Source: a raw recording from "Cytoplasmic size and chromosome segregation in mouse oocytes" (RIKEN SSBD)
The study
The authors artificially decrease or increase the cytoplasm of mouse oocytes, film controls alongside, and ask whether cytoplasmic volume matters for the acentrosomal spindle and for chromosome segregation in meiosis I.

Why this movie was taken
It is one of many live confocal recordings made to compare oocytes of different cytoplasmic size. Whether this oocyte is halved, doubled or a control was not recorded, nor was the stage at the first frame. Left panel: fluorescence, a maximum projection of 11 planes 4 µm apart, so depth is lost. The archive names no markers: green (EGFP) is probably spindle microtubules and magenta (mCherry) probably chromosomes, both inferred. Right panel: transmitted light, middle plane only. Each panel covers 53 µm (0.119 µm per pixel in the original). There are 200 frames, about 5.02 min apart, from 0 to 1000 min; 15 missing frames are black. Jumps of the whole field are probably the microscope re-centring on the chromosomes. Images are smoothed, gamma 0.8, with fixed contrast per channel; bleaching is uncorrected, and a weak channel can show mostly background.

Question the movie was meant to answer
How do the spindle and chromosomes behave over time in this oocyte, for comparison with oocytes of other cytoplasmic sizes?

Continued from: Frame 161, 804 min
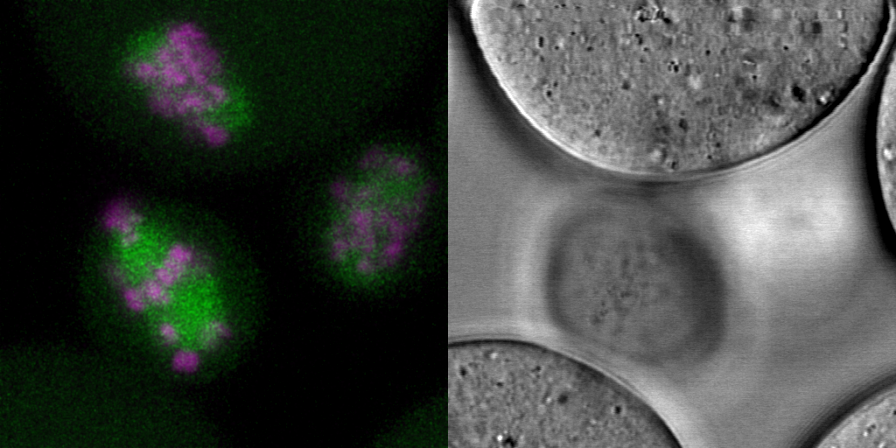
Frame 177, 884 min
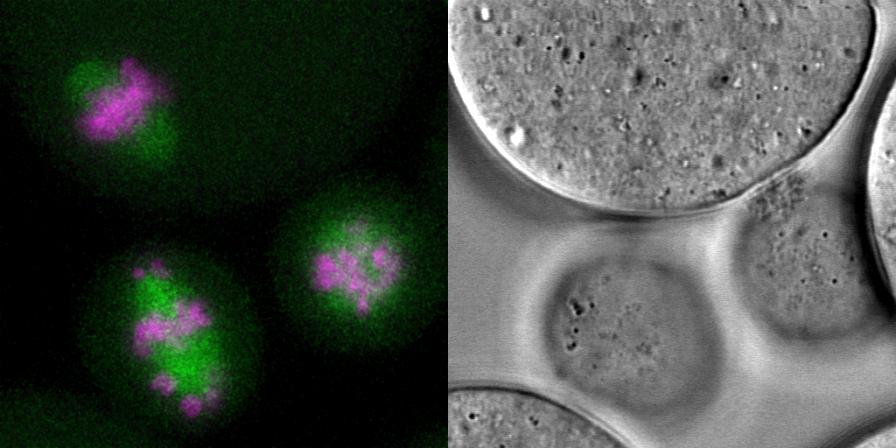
The upper oocyte has congressed its chromosomes onto a compact plate, so its new spindle now looks like metaphase II. Chromosomes scattered along the spindle at 804 min draw in by 829 and form a rough band with microtubules on both sides by 844. They look like a round cluster at 869, probably through tilt, then a plate about 12 by 5 µm across a spindle about 15 µm long at 884. Sister kinetochores attaching to opposite poles could drive this. The spindle lies roughly parallel to the nearest cortex in this plane, as is known for mouse eggs, which normally arrest here through Emi2.

Its polar body's microtubules strengthen into two lobes around scattered chromosomes by 869 min. The ring seen at 884 is probably that spindle turned end-on, supporting an M-phase state.

The smaller cell keeps its central band as its spindle swings, so turning alone did not create that alignment. Chromosomes stay stranded at both poles, and none of the three spindles shows anaphase.

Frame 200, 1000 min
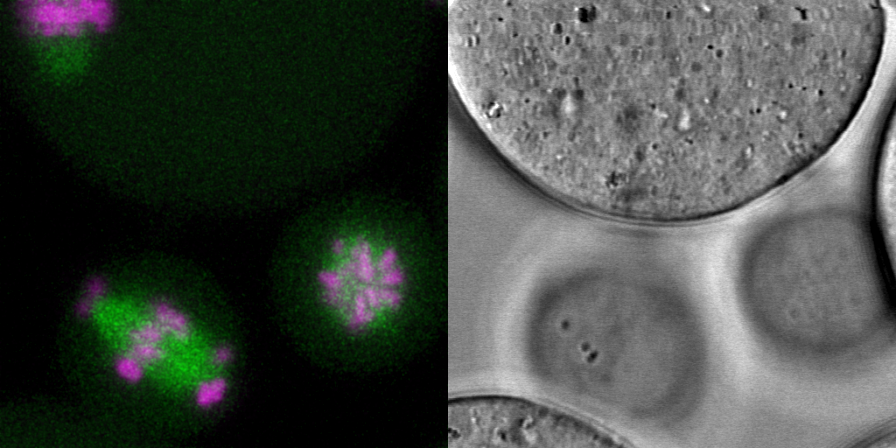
The upper oocyte holds in metaphase II. Its chromosomes stay in a plate about 11–12 µm long for nearly two hours while the spindle turns, with no chromatids separating. Emi2 blocking APC/C would explain this, although the checkpoint could contribute and the plate is partly out of view by 1000 min.

Its polar body has also built a bipolar spindle. By 925–955 min a central band lies between two microtubule lobes, with a chromosome stranded near each pole. At 960 min the band appears as a rosette, at 965–970 as a side-on plate again, and at 985–1000 once more mainly as a rosette. These quick alternations show one plate seen from changing angles, so alignment is not lost when the rosette appears. Abscission remains unresolved.

The smaller cell keeps its central band, though looser after 905 min, and chromosomes remain stranded at both poles, about 18 µm apart. They have stayed there since at least 804 min, suggesting poor attachment or weak congression. No anaphase follows in either small cell, so M-phase arrest, by the checkpoint or inherited Emi2, is plausible.

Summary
Meiosis I in mouse oocytes builds a spindle without centrosomes, then uses it to halve the chromosomes with minimal loss of cytoplasm. The first oocyte loses its germinal vesicle between 10 and 15 min. The inferred microtubules gather around condensed bivalents by 50 min and form a ball or end-on spindle ringed by them from about 126 to 352 min. An oval spindle, probably bipolar, is evident by 367–382 min and a ragged plate by 508. Homologues separate between 558 and 563 min, presumably through APC/C and separase, and a polar body bulges by 568. The sets hold about 27 µm apart from 588 to 618 min, then reach 30 µm at 633.

Axis and neighbours carry over through 563–573 min, so the telophase cell is probably the same oocyte. A second oocyte holds in metaphase until 673 min and is in anaphase by 683. Its midzone narrows to a waist by 704 min and a faint link by 764; its separation also pauses, at 22 µm, before reaching 27 µm at 749. With no nucleus re-forming, chromosomes disperse around a new spindle by 784–789 min, align by 884 and hold to 1000 min, consistent with metaphase II arrest.

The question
This movie answers it partly. In the first oocyte the spindle takes about six hours to look bipolar, and anaphase begins about nine hours after envelope breakdown (15, 126, 352–382, 508, 558–563 min). Its segregation is followed from onset through telophase without a laggard or bridge, apart from one trailing arm gone by 593 min. The second oocyte also segregates without visible laggards (683–724 min).

The comparison with cytoplasmic size is not answered. The first oocyte's 53–54 µm width and missing zona suggest a halved oocyte, but its treatment is unrecorded. In three other recordings of this set, two larger oocytes inside a zona enter anaphase about 7.5 hours after breakdown, and a zona-free one about 55–57 µm wide only after about 14 hours. Four cells of unknown treatment cannot show a size effect. Bipolar shape appears early in some and late in others of either size, and projection hides tilt, so bipolarisation time and spindle length are uncertain.

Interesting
1. Both small cells, probably polar bodies, build bipolar spindles. One has a central band but keeps chromosomes stranded at its poles from at least 804 to 1000 min; the other, by 955 min, also has a plate with a chromosome near each pole. A tiny cytoplasm may allow assembly yet impair congression. I am confident of the spindles, less of identity or cause. Tracking kinetochores and Mad2 in 3D, and enlarging polar bodies by fusion with cytoplasm, would test this.

2. Both oocytes may start anaphase soon after incomplete alignment: the first within ten minutes of a bivalent lying apart (553 min), the second within ten minutes of a faint poleward body (673 min). The checkpoint, known to respond weakly to a few misaligned chromosomes (PMC3898714), may tolerate this, or the bivalent congressed between frames. Confidence is moderate. Faster imaging of kinetochores with a securin reporter would tell.

3. In both oocytes the polar body's half of the midzone holds about twice the inferred microtubule signal of the oocyte's half (588–633 and 698–749 min), and a larger oocyte of the set shows a milder bias. The furrow may cut the midzone off-centre, or microtubules may be lost faster in the oocyte. Confidence in the asymmetry is fair, because depth and saturation affect it; confidence in the cause is low. Photoactivated tubulin in full 3D stacks would measure turnover on each side.

